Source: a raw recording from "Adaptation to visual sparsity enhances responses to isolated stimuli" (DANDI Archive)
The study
The authors image genetically targeted neurons of the motion-vision pathways in the optic lobe of living, head-fixed Drosophila viewing light and dark patterns. They ask whether and how these neurons adapt to stimulus sparsity, that is, whether contrast changes are rare and isolated or dense.

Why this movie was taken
It is one of many recordings made to compare cell types under such stimuli; it was not chosen for what it shows and may be uneventful. Mi1 neurons (ON-pathway medulla cells) express the voltage sensor ArcLight (slightly dimmer = depolarised) in a female aged 2-7 days (listed genotype +;ArcLD;R19F01). One optic-lobe plane. Top: fluorescence. Bottom: difference from each pixel's median in this clip (grey none, white brighter, black dimmer). The clip is about the first minute (0 to 59.62 s) of 15 min: 156 frames, each averaging 5 raw frames at a stated 13 frames/s (about 0.38 s per frame; the file also carries a conflicting rate), so fast voltage changes are blurred. Background subtracted, smoothed (more in the bottom panel), enlarged 2x; no motion or bleaching correction added to the authors' motion correction. Stimulus identity and times are not recorded; scale unknown. Speckle is photon noise, paired black and white edges may be motion, faint stripes may be stray stimulus light.

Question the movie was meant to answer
Does Mi1 fluorescence change during visual stimulation, and if so when, where and in which direction?

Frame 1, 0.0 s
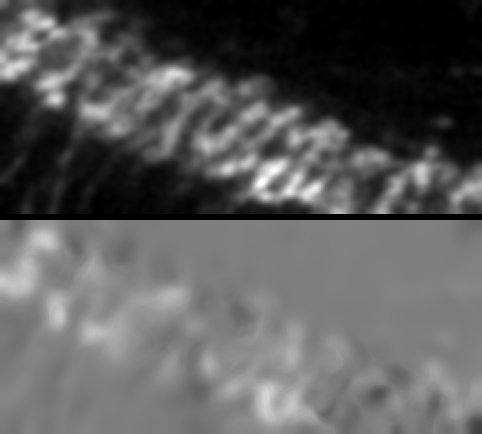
Mi1 neurons repeat once per column across the medulla, so each reports brightness changes from one small patch of visual space. From other work, photoreceptors drive L1, whose glutamate inhibits Mi1. A brightness increment hyperpolarises L1 and relieves that inhibition, so Mi1 depolarises and passes an ON signal to the direction-selective T4 cells through cholinergic synapses. Mi1 arborises mainly in medulla layers M1, M5 and M9/10. Here ArcLight in the membrane outlines a band of closely packed, elongated arbors, probably neighbouring columns in one of these layers, with thin neurites leaving one side; the frame cannot settle which layer.

The experiment asks how Mi1 voltage follows contrast changes, and ultimately whether sparse and dense changes produce different adaptation. Depolarisation should appear as slight ArcLight dimming, with the fastest part blurred by averaging.

At the outset many of the strongly labelled arbors are brighter than their clip median, with small dim patches among them. Taken at face value, the cells would be more hyperpolarised than they are later, but sensor not yet bleached would give the same excess, and the bright-dark neighbours suggest slight displacement. One frame cannot separate these, so no visual response can yet be claimed.

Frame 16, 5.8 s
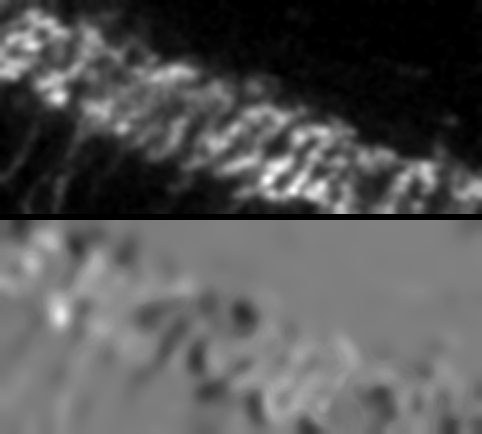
The Mi1 layer drifts and then shifts abruptly relative to the imaging plane, so the laser samples different parts of the same arbors. The early excess of ArcLight signal in the arbors near the neurites weakens but is still there at 5.4 s, and the layer as a whole loses about 9% of its brightness by 5.8 s. Dim patches among the mid-band arbors appear by about 3 s, deepen by 4.6 s and nearly vanish again at 5.0-5.4 s. Between 5.4 and 5.8 s, within one averaged frame, they return much darker, a varicosity-like spot at the band's edge brightens, some arbors lose definition and others sharpen.

The dim patches are roughly arbor-sized, and the last step is fast enough for a visual response, so depolarisation of a few Mi1 columns could contribute. But voltage would not redraw arbors, and neighbours change in opposite directions, so movement through and within the plane, perhaps driven by muscle activity, explains the step better. Bleaching could add to the smooth loss of brightness but would not brighten some membrane while dimming its neighbours. No visual response is established.

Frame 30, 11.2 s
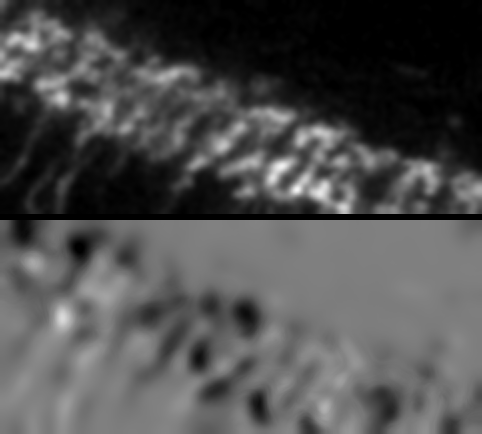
The Mi1 arbors largely hold the displaced position they took at 5.8 s, while the layer as a whole keeps fading, with no sign of a discrete visual response. Total ArcLight brightness falls by about 12% over this interval, more in the half of the band nearest the neurites than at the far end. The dim patches among the mid-band arbors deepen in the same places, and patches along the outer edge, opposite the neurites, darken too. The thin neurites below the band do not fade with the arbors and can be followed along longer, curved paths. The varicosity-like spot brightens until about 7.7-8.5 s, then partly fades, as expected if a small structure crosses the focal plane.

If the fading were voltage alone, Mi1 cells would be depolarising steadily for over five seconds. Sustained depolarisation is possible, but it would dim the neurites too, and no shared onset or recovery suggests a stimulus. A slow drift of the layer out of focus, on top of the earlier shift, explains more of this; bleaching should also have dimmed the neurites. A small voltage change could be hidden beneath it, so the direction of any Mi1 response remains unknown.

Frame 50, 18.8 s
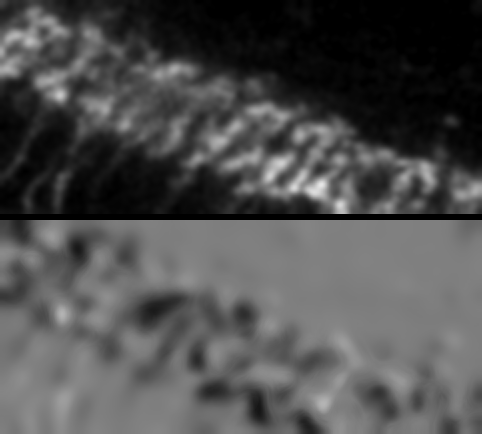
The Mi1 arbors stay in the displaced position they took at 5.8 s, and the layer stops fading. Total ArcLight brightness levels off, staying within a few per cent from about 11 s. The arbors slip slightly, mostly between about 13 and 15.5 s: dim patches along the outer edge partly recover and the bright varicosity-like spot fades, while a patch among the mid-band arbors broadens, then stays dim, and weaker dim patches appear elsewhere in the band. The arbors keep their overall arrangement, and the neurites stay in view.

Recovery of the dim patches could in principle be Mi1 repolarising after depolarisation. However, neighbouring columns change in opposite directions over seconds, and the change is patchy rather than following whole columns. Neurons at different retinotopic positions can respond differently, but tissue slipping a little in the plane explains this mixture more simply. From about 15 s the whole layer also begins to flicker by 1-2%, brightest at 16.2 and 18.5 s. Such shared changes suit voltage better than the patches do, but two peaks cannot show a link to the stimulus.

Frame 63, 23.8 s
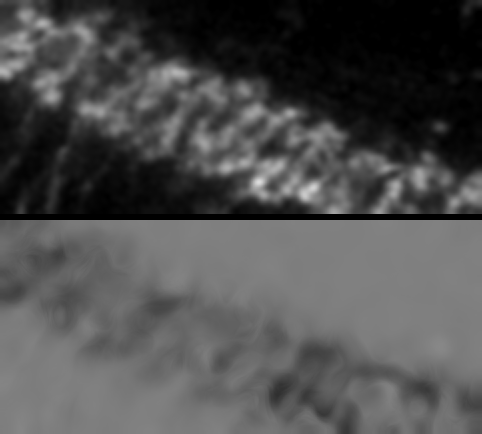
The Mi1 arbors leave the displaced position they had held since 5.8 s and return toward the pattern seen in the first seconds. Until about 20.8 s the patchwork of ArcLight differences holds almost still; between then and 21.9 s the darkest patches weaken sharply, and they keep fading until about 23 s. The neurites and an isolated spot outside the band shift together, while arbor outlines rearrange and the neurites become less distinct, so the tissue probably moves both within the plane and through it.

What remains is mild dimming across much of the layer, strongest in a group of arbors toward the end where the isolated spot lies. Dimming is the direction expected if many Mi1 cells depolarise. However, the layer's total brightness does not change as the arbors move: it has been this low since about 11 s. The shift has therefore exposed a lasting loss of brightness by removing the patches that overlay it, and no new depolarisation is needed. Defocus or bleaching could explain the loss equally well.

A faint shared flicker continues, with a dip of about 1% at 20.4 s and a brief peak at 22.3 s. Its cause is not yet clear.

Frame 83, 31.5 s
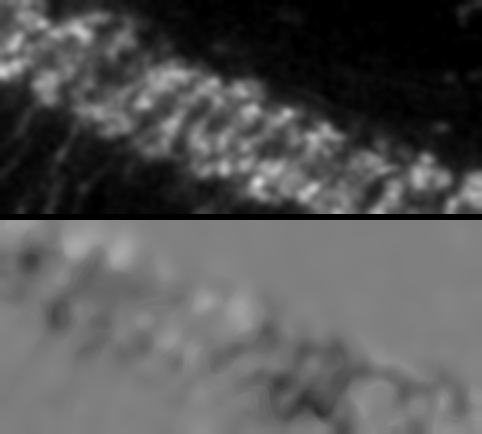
The whole Mi1 layer begins to brighten from about 25 s, gaining roughly 11% by 31.5 s, while its arbors hold nearly still. The mild dimming therefore lightens, first in the mid-band arbors; the dim group toward the far end is slower to recover. Between 30.8 and 31.2 s the tissue shifts through the plane: patches brighten at once along the outer edge and among the mid-band arbors, a ring-like arbor near the neurites fills in and breaks up, and extra neurites become clearer. Voltage would not redraw arbors, so displacement explains that step.

On top of the rise runs a small rhythm that is more likely tied to the stimulus. Faint stray light in unlabelled tissue is stronger for about 2 s in every 4 s, which probably marks when the display is bright. The layer dips by about 1% as that light comes on (24.4 and 28.5 s), recovers, peaks just before it goes off (26.5 and 30.4 s), then drops by 1-2%. The first dip is the direction expected if Mi1 depolarises at a light increment, as it does in other recordings (PMC6845231). The drop at light-off is not expected from an ON cell. A focus change tied to the stimulus could add to either.

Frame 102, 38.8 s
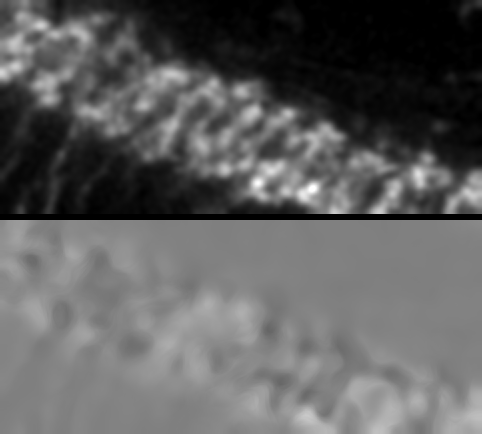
The Mi1 layer keeps brightening, by about 16% over this interval, through both the shifted position it holds until about 36.5 s and the move back over the next two seconds. By 37.7 s the bright outer-edge patches fade, and a ring-like arbor near the neurites re-forms by 38.8 s, as the anatomy returns. The long-lasting dim group near the far end lightens gradually throughout, so the general rise as well as the return of the tissue removes it. By 38.8 s mild brightening spreads through mid-band and far-end arbors; this continues the rise, and nothing marks a new onset there.

The 4 s rhythm continues across these changes. The layer dips by about 1.6% as stray stimulus light comes on (32.5 and 36.5 s), brightens during the lit half to sharp peaks at 34.6 and 38.8 s, and drops by 3-4% after the first of them, at light-off. The dip and rebound at 32.7-33.8 s belong to this cycle, with arbor outlines barely changing. Brief Mi1 depolarisation at light-on could produce the dips. They are uneven across the arbors, however, so small displacements probably contribute, and the drop at light-off still lacks an obvious voltage explanation.

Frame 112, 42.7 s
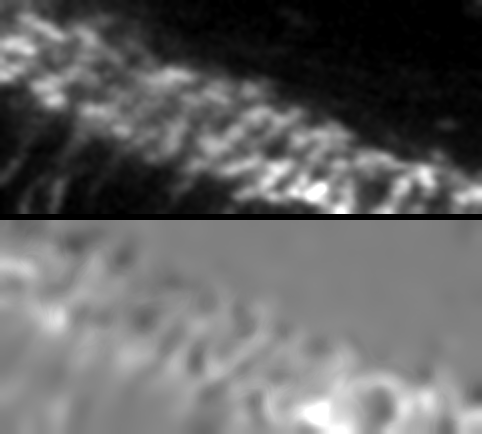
The Mi1 layer brightens by a further 5% or so while its arbors hold their position, then jerks out of it between 42.3 and 42.7 s. During the hold the small stimulus-linked rhythm goes on: the layer falls slightly after its peak at 38.8 s, dips again by about 1.7% as stray stimulus light returns near 40.6 s, and climbs until 42.3 s. Brief Mi1 depolarisation at light-on could produce the dip; the steady climb is too slow for a flash response and continues the rise that began at about 25 s.

The jerk is as fast as a visual response, but it redraws the tissue: the ring-like arbor near the neurites breaks up, mid-band arbors become slanted and less distinct, and neurites below the band grow clearer. Excess ArcLight signal gathers along the neurite side, most strongly in far-end arbors, while patches along the outer edge dim. Voltage cannot rearrange arbors this way, so the tissue has probably moved within and through the plane, perhaps driven by a muscle contraction. It falls close to the moment the stray light goes off, so a visual trigger is possible, but one event cannot show it. Any simultaneous Mi1 voltage change is hidden.

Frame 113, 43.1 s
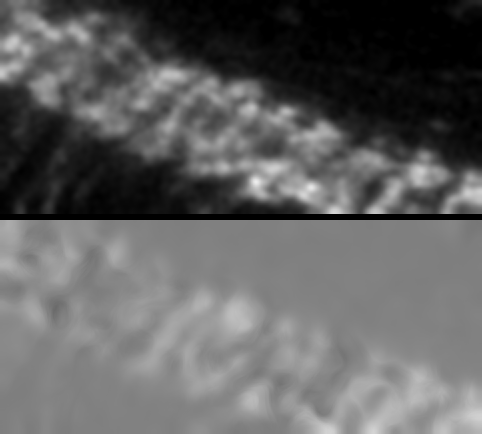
The Mi1 arbors spring most of the way back toward the position they held before the jerk within one averaged frame (about 0.4 s). Rounded arbor outlines reappear in the mid-band, though softly, the neurites below become fainter, and the dim outer-edge patches and excess ArcLight signal along the neurite side largely fade together. Such a fast, reversible displacement fits a brief twitch, perhaps a muscle contraction pulling on the brain, better than slow relaxation. The softness suggests that the tissue was still moving while this frame was averaged.

What remains is mild brightening in mid-band and far-end arbors, including one compact patch near the outer edge, with few dim counterparts. The layer's total brightness is within about 2% of its value just before the jerk, so the brightening was there already and the twitch did not add to it. Any Mi1 response to the stimulus at this moment cannot be separated from the movement.

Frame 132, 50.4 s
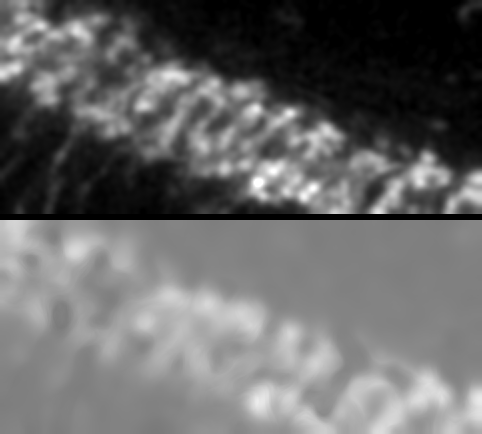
The Mi1 arbors finish recovering from the twitch by 44.2 s, when their outlines and the neurites sharpen, and then hold almost still while the layer brightens by a further 9%. This continues a rise that began at about 25 s and has now reached nearly 50%. It spans the whole band, is greatest along the outer edge in this interval, and the thin neurites outside the band have brightened as well.

Widespread brightening is what Mi1 hyperpolarisation would produce, but the size argues against it. In cultured cells a 100 mV depolarisation dims ArcLight by 30-40% (PMC4242678), so a rise this large would need an implausible hyperpolarisation. Bleaching would go the other way. Labelled membrane coming slowly into better focus, or more light being collected from it, is more likely.

The faster rhythm is a better voltage candidate. The layer dips by nearly 3% at 45.0 s and by about 1.5% at 48.8 s, each time as stray stimulus light comes on, and recovers within about half a second. Mi1 depolarising at a light increment would look like this. It also peaks at 46.9 s, before the light goes off, and then drops; an ON cell should brighten at that switch, so voltage alone does not explain the cycle.

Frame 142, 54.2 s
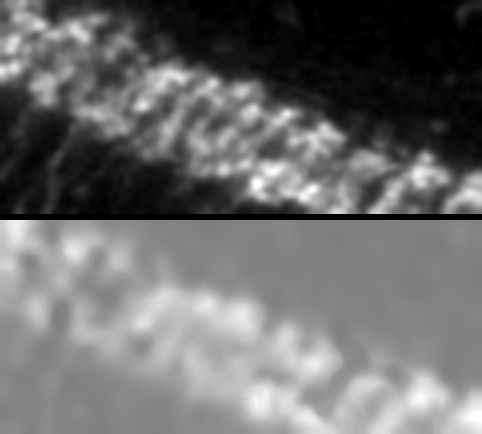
The Mi1 layer approaches the top of its slow rise, gaining about 5% more by 54.2 s, while its arbors hold almost still. The excess ArcLight signal stays in the same outer-edge, mid-band and far-end arbors. By 54.2 s it looks more even across the mid-band and fine arbor detail softens slightly, probably a small movement or focus change.

The swings on top of this rise follow the stimulus cycle. The layer peaks at 50.8 s, near the moment stray stimulus light goes off, falls by about 4% by 51.5 s and recovers by 52.7 s. As the light returns it dips by nearly 4% at 53.1 s and recovers at 53.5 s. The second dip has the sign and speed expected if Mi1 depolarises at a light increment. The first does not suit an ON cell, which should hyperpolarise and brighten when the display darkens.

In similarly labelled membrane, a shared voltage change should alter arbors roughly in proportion to their resting signal. Here the slow excess remains uneven, and small dim patches persist among arbors near the neurites. Columns could differ in their visual input, yet a stable focus offset explains that fixed pattern at least as well.

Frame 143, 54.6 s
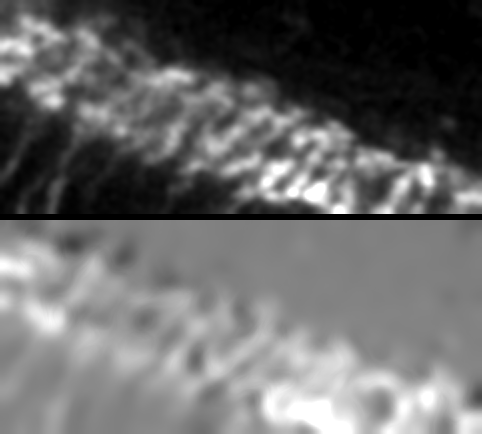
The Mi1 layer jerks again, within one averaged frame (about 0.4 s), and in much the same way as at 42.7 s. Mid-band arbors lose their rounded outlines and become slanted, neurites below the band grow clearer, and excess ArcLight signal gathers along the neurite side, most strongly in far-end arbors. The outer edge loses most of its earlier excess, and small dim patches line part of it. A repeat of this pattern suggests a recurring push along a similar path, probably a muscle contraction moving the brain, with the tissue shifting both within and through the plane.

This jerk, like the first, comes close to the moment stray stimulus light goes off. The display might therefore trigger the movement, but most cycles pass without one, and two cases could coincide by chance. Outer-edge dimming alone could be Mi1 depolarising, but voltage cannot redraw arbors or reveal neurites, so displacement must dominate. Any voltage response here is hidden.

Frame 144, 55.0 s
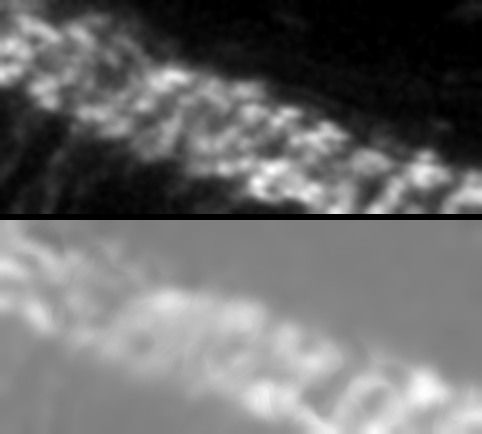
The Mi1 layer springs back toward its earlier position within one averaged frame (about 0.4 s), completing a second jerk and return much like that at 42.7-43.1 s. Slanted mid-band arbors become rounded again but soft, neurites below the band fade, and the dim outer-edge patches vanish while the strong excess along the far-end neurite side shrinks. This repeat strengthens the case for a brief twitch, probably muscular, followed by elastic recoil of the tissue.

The returning layer is broadly brighter than its median, including the outer edge and mid-band, with few dim counterparts. Widespread Mi1 hyperpolarisation would brighten ArcLight this way, but the layer's total brightness is within 1% of its value just before the twitch. The excess therefore belongs to the slow rise already under way. Its smoothness, and a ring-shaped excess in the far-end arbors, suggest that the tissue was still moving during the averaged frame. Any response to the change in the display near this time cannot be separated from the recoil.

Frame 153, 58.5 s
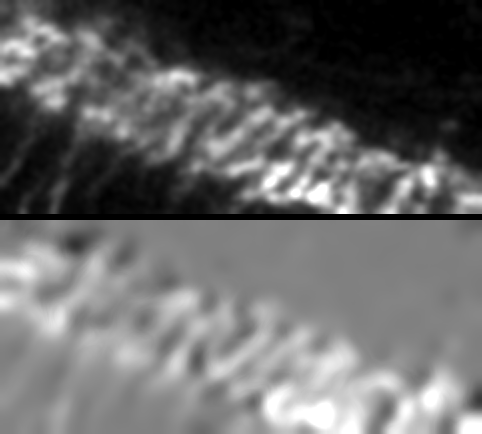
The Mi1 layer completes its recoil by 55.4 s, holds still for over two seconds, then jerks a third time between 58.1 and 58.5 s. Arbor outlines and neurites sharpen at 55.4 s, so the soft, even excess at 55.0 s was probably partly a blend of positions as the tissue returned. During the hold, the ArcLight excess keeps a fixed pattern in mid-band, outer-edge and far-end arbors, and the slow rise in brightness has levelled off. The light-on near 57 s brings no clear dip this time, so the small response-like dips are not reliable from cycle to cycle.

The new jerk repeats the familiar pattern and is the largest: arbors become slanted, neurites grow clearer, excess gathers along the far-end neurite side, and dim patches line the outer edge. Such similar displacements suggest one recurring mechanical cause, probably muscular. They come about 12 and 4 s apart, close to three cycles and one cycle of the stray stimulus light, and all three fall within about half a second before its switch to dark. That makes a visually timed movement plausible, though three events are few. Any voltage response during the jerk remains hidden.

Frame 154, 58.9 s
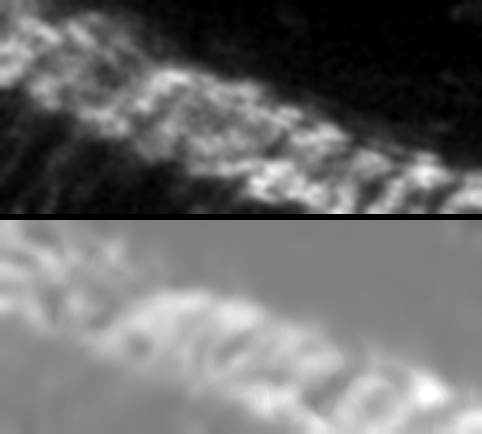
The Mi1 layer springs back from its third jerk within one averaged frame (about 0.4 s), as it did at 43.1 and 55.0 s. Slanted mid-band arbors give way to a softer, rounder texture, neurites below the band fade, and the dim outer-edge patches disappear. The strong ArcLight excess along the far-end neurite side shrinks, leaving a compact bright spot and a ring among the far-end arbors. A third quick return fits elastic recoil after a brief twitch, probably muscular.

A smooth excess now covers the mid-band and outer edge, with few dim counterparts. Widespread Mi1 hyperpolarisation would brighten the sensor this way, and a change in behavioural state accompanying the twitch could conceivably alter Mi1 voltage. However, total brightness is within 2% of its value before the twitch, and the same soft excess appeared during the previous recoil, when outlines sharpened one frame later. Averaging across moving tissue, added to the slow rise already present, is the simpler explanation. Stray stimulus light goes off at about this time, but any voltage response to that switch cannot be separated from the recoil.

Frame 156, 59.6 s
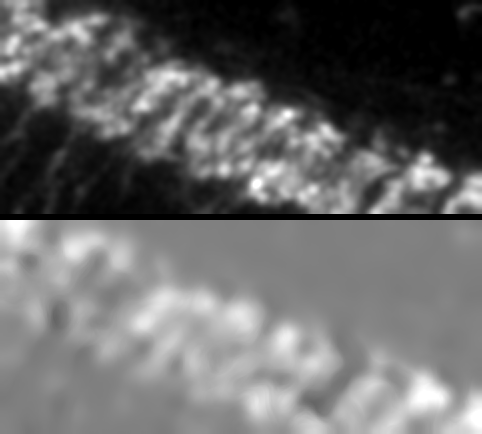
The Mi1 layer finishes its third recoil by 59.2 s and then holds still to the end of the clip at 59.6 s. Arbor outlines and the neurites sharpen, and the smooth ArcLight excess breaks into discrete patches along the outer edge and among mid-band and far-end arbors, with small dim gaps near the neurites. The same sharpening followed the second recoil, which supports the view that the soft texture at 58.9 s was partly a blend of positions. The layer dims by about 3% by 59.6 s, after the stray stimulus light has gone off, but one frame cannot separate a response from the last of the recoil.

The layer ends about 50% brighter than at 20-25 s. That is too large to be Mi1 hyperpolarisation and better explained by slow focus or collection changes. Twitches and two other shifts redraw the arbors. Beneath both, Mi1 fluorescence follows the display weakly: from about 15 s, most 4 s cycles bring a dip of 1-4% as the light comes on, the depolarising direction for an ON cell, and a second dip at light-off that voltage alone does not explain. Nothing here bears on adaptation to sparsity.

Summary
Mi1 neurons, one per medulla column, relay brightness increments to T4. From other work, light hyperpolarises L1, reducing its glutamatergic inhibition of Mi1, so Mi1 depolarises (PMC6845231) and ArcLight should dim. Here ArcLight outlined a layer of packed Mi1 arbors with thin neurites leaving one side. Three things changed its signal. Movement redrew the arbors: an abrupt shift at 5.8 s held until about 21 s, a smaller shift at 31.2 s reversed at 36.5-38.8 s, and brief jerks came at 42.7, 54.6 and 58.5 s, each recoiling mostly within one averaged frame. Slow drift changed the layer's total brightness: it fell by about 20% from 0 to 11 s, stayed level until about 25 s, then rose by about 50% until 54 s and levelled off. Finally, a small rhythm of about 4 s, visible from about 15 s, followed faint stray light from the display.

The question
Partly answered: yes, weakly. Stimulus times are not recorded, but stray light in unlabelled tissue is stronger for about 2 s in every 4.06 s (at the stated frame rate), with the bright half starting near 4.1, 8.1, 12.2 s and so on. From about 15 s Mi1 fluorescence repeats at the same period, across most of the layer. It dips by 1-4% (typically 1.5%) at ten of eleven light-on switches, climbs to a peak around light-off, then drops by 1-4% again. The light-on dip has the direction expected for depolarisation. Four other ArcLight flies of the study show the same 4 s period and also dim at light-on, by up to about 12% in the clearest, but they brighten at light-off, as a hyperpolarising ON cell should. The second dip here is therefore unexplained. Sideways movement does not account for the rhythm; a focus change locked to the display could contribute. No rhythm is evident before 15 s. The slow 50% rise is too large for voltage, given 30-40% for 100 mV in cultured cells (PMC4242678). Adaptation to sparsity cannot be judged.

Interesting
1. The three jerks displace the layer similarly, and the jerked pose resembles the one held early in the clip, up to 21 s, more than the later one. All three fall within about half a second before the stray light goes off. A visually timed movement, perhaps muscular, is plausible, but three events could align by chance. Film the legs and proboscis, and log the stimulus.

2. The layer brightens by about 50% over 30 s and its neurites by about 30%, while arbor outlines barely change. I think focus or light collection is the cause; none of the four other ArcLight flies shows so large a drift in its first minute. Co-express a red membrane marker and take ratios.

3. This fly responds more weakly than the others and dips at both light switches. Its plane may hold arbors from more than one layer, or display-locked tissue motion may mix with voltage; both are guesses. Repeat the same flashes at several depths, with a voltage-insensitive marker.

